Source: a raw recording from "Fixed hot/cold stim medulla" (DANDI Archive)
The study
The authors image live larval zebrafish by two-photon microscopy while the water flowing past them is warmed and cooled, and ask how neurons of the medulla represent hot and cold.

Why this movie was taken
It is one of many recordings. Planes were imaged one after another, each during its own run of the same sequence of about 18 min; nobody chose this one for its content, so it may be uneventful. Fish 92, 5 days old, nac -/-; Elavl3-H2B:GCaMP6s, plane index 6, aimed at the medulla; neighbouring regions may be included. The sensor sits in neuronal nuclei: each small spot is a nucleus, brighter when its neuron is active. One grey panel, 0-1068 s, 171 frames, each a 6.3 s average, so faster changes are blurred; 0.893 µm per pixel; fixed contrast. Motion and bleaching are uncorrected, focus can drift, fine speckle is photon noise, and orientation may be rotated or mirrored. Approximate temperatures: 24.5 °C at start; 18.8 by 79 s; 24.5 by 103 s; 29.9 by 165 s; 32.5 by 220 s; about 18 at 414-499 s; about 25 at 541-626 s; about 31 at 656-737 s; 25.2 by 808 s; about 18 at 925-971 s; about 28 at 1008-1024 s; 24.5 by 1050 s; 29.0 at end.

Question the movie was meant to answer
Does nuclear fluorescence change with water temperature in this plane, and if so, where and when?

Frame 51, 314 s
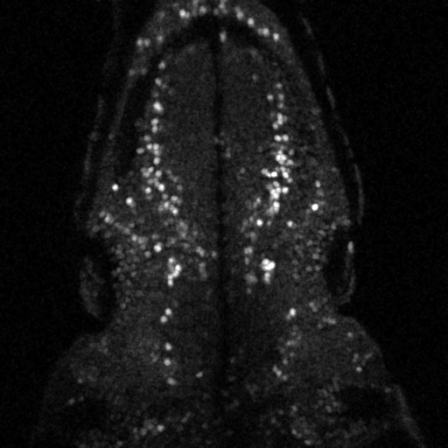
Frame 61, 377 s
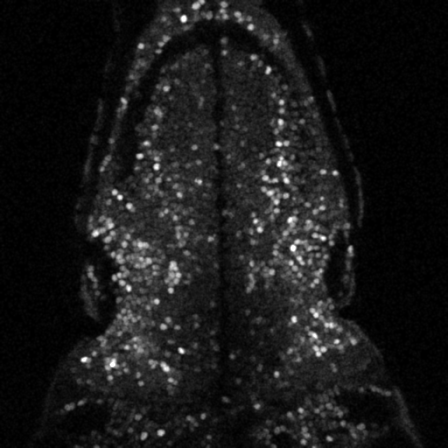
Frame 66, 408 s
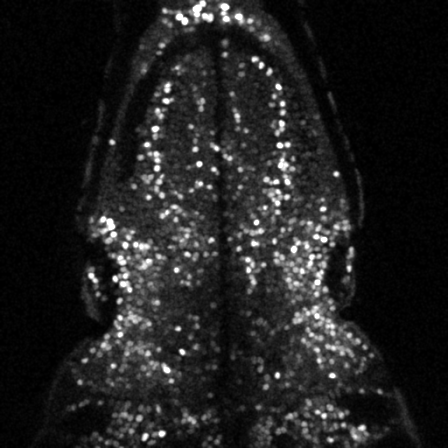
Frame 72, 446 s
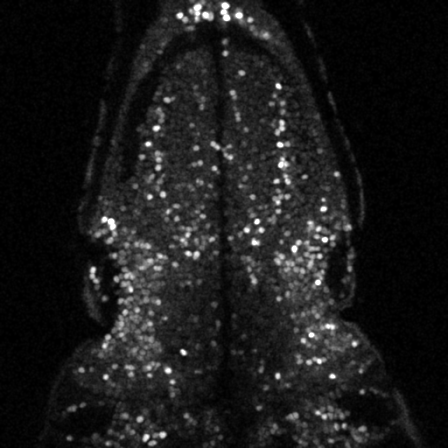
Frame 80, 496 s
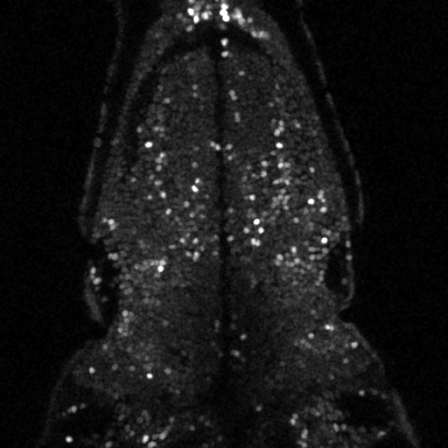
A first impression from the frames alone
A bilateral cluster seems to accumulate and hold a heat signal. Seen: the cluster is faint at 182 s after mild warming, intense by 239 s, and remains so to 333 s, fading at 364-377 s. In the second heating it is almost absent at 666 s, visible at 697 s and still brightening at 760-766 s when the water is already cooling. It fades only near neutral temperature. This lag and hold repeat and exceed what the slow reporter alone should give, since other nuclei rise and fall within tens of seconds. Inference: leaky integration of heat, sustained recurrent firing, or a slow neuromodulatory state. Depth drift with tissue warming is the main alternative.

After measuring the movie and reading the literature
Paired hindbrain cells follow heat about 40 seconds late
In one larval zebrafish, six measured cells in two mirror-image hindbrain groups lit up tens of seconds after the water got hot and stayed lit tens of seconds after it cooled again, which a shifting focus does not seem to explain, although whether they truly add up heat over time could not be shown.

First what went against the finding. The idea that the cluster accumulates heat is not supported. During the long first hot hold brightness falls slightly in 6 of 6 nuclei, and 2-65% of pixels in these nuclei are at the display ceiling, so plateau shape cannot be trusted. A fixed delay of 32-41 s predicts one heating from the other as well as a leaky filter does: each wins in 5 of 6 nuclei in one direction. The tests the claim needs, graded pulse length, behaviour and cell identity, cannot be run on this recording. No other fish (0 of 2) shows the paired group.

What is seen is a slow, repeatable response. Two compact groups flank the midline of the medulla, dark in neutral and cold water and very bright in heat. In the second heating, water reaches 31 °C at 656 s, but 6 of 6 nuclei are half-on only at 691-704 s and half-off at 798-817 s, well into cooling. The first heating agrees for onset in 6 of 6 and offset in 5 of 6. At 28 °C, all six are several times brighter while water cools than while it warms. The lag is also present at 25% of maximum, below the clipped range.

Could the data handling produce this? Averaging to 6.3 s frames cannot create lags of 30 s or more. Clipping distorts the plateau. Single-plane imaging is the real danger: warming shifts the picture (r=0.94) and moves the focal plane by a fraction of the plane spacing. Using skin outline as a depth gauge, skin pattern does not predict cluster brightness (R2 -0.09), whereas smoothed temperature does (0.91, fitted), and the cluster rises while head width is constant. Matching is imperfect: 14 of 19 bright blocks have a neutral match at r>=0.85, 8 at r>=0.90. Drift is unlikely to be the cause, not fully excluded.

The lag is not unique to the cluster. Of 211 heat nuclei, 11 are late at both ends under cuts chosen after looking, 5 of them in the cluster; 7 selected nuclei elsewhere in the plane also turn off late in the second heating (792-829 s). In the adjacent plane, 4 of 7 nuclei there are late in the second heating, possibly the same cells.

The cause is untested: delay, filtering, slow tissue warming or heat-driven behaviour all remain. PMC10310322, which I opened, cites earlier reports of temperature-integrating zebrafish neurons. What remains is a located example in one fish, of modest interest.

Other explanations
1. Focus drift: real, but about 0.1 as the cause of the time course. Against: skin pattern predicts nothing (R2 -0.09); rise at constant head width; 14/19 bright blocks have a neutral match at r>=0.85 with the cluster dark. For: match >=0.90 in only 8/19; local brain texture co-varies; skin depth is assumed to follow brain depth.

2. Reporter lag alone: about 0.05. A static response with a 12 s kernel gives R2 0.35-0.53 in 6/6 nuclei, and most heat nuclei with the same sensor are faster. The 12 s was assumed, not measured; the rapid 113 s burst is a poor control because of movement.

3. Slow warming of deep tissue or mounting gel, or an imprecise temperature log: about 0.1. 76 of 211 heat nuclei are half-on by about 214 and 663 s, but these could be skin-driven or rate-coding.

4. Fixed delay or switch rather than integration: not separable; sub-versions of the main explanation.

5. Secondary to swimming, breathing or arousal in heat: about 0.15; no behaviour data, not testable.

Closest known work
PMC10310322 (MINE, eLife 2023; opened by keyword) is nearest: larval zebrafish, nuclear GCaMP6s, two-photon, laser heat. It states that earlier work found rate-of-change neurons (Haesemeyer 2018) and 'neurons whose activity is consistent with integration of temperature fluctuations' (Haesemeyer 2019); I saw those two only as citations and did not open them. Same: animal, sensor, slow or integrating temperature neurons. Different: laser heat and a 10 s history window. What is left as new is only the place and scale: a compact paired medullary group, lag about 30-60 s in water-flow heating, in one fish; it was not described in the passages read.

PMC12151342 (2025; opened by keyword): temperature-motor mixed selectivity; no such cluster in passages read.

PMC5282529 (abstract only): noxious stimuli and ventral raphe; a different nucleus.

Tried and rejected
Brain texture as depth gauge: it tracked the cluster and suggested drift, but contains activity. Dark-crescent gauge: also contaminated by heat activity. Replaced by skin outline and pattern; that skin is activity-free is an assumption. My earlier depth-match statement (r 0.91-0.94 for all bright blocks) is narrowed: several of those matches were cold or cooling frames, one (392 s) at the tail of the cluster's own decay; the neutral-only result is 14/19 at r>=0.85. 'Cluster still brightening' and plateau comparisons dropped because of clipping. A half-time script failed on missing values, rerun. No convincing paired homologue in fish 72. One search refused at the limit.

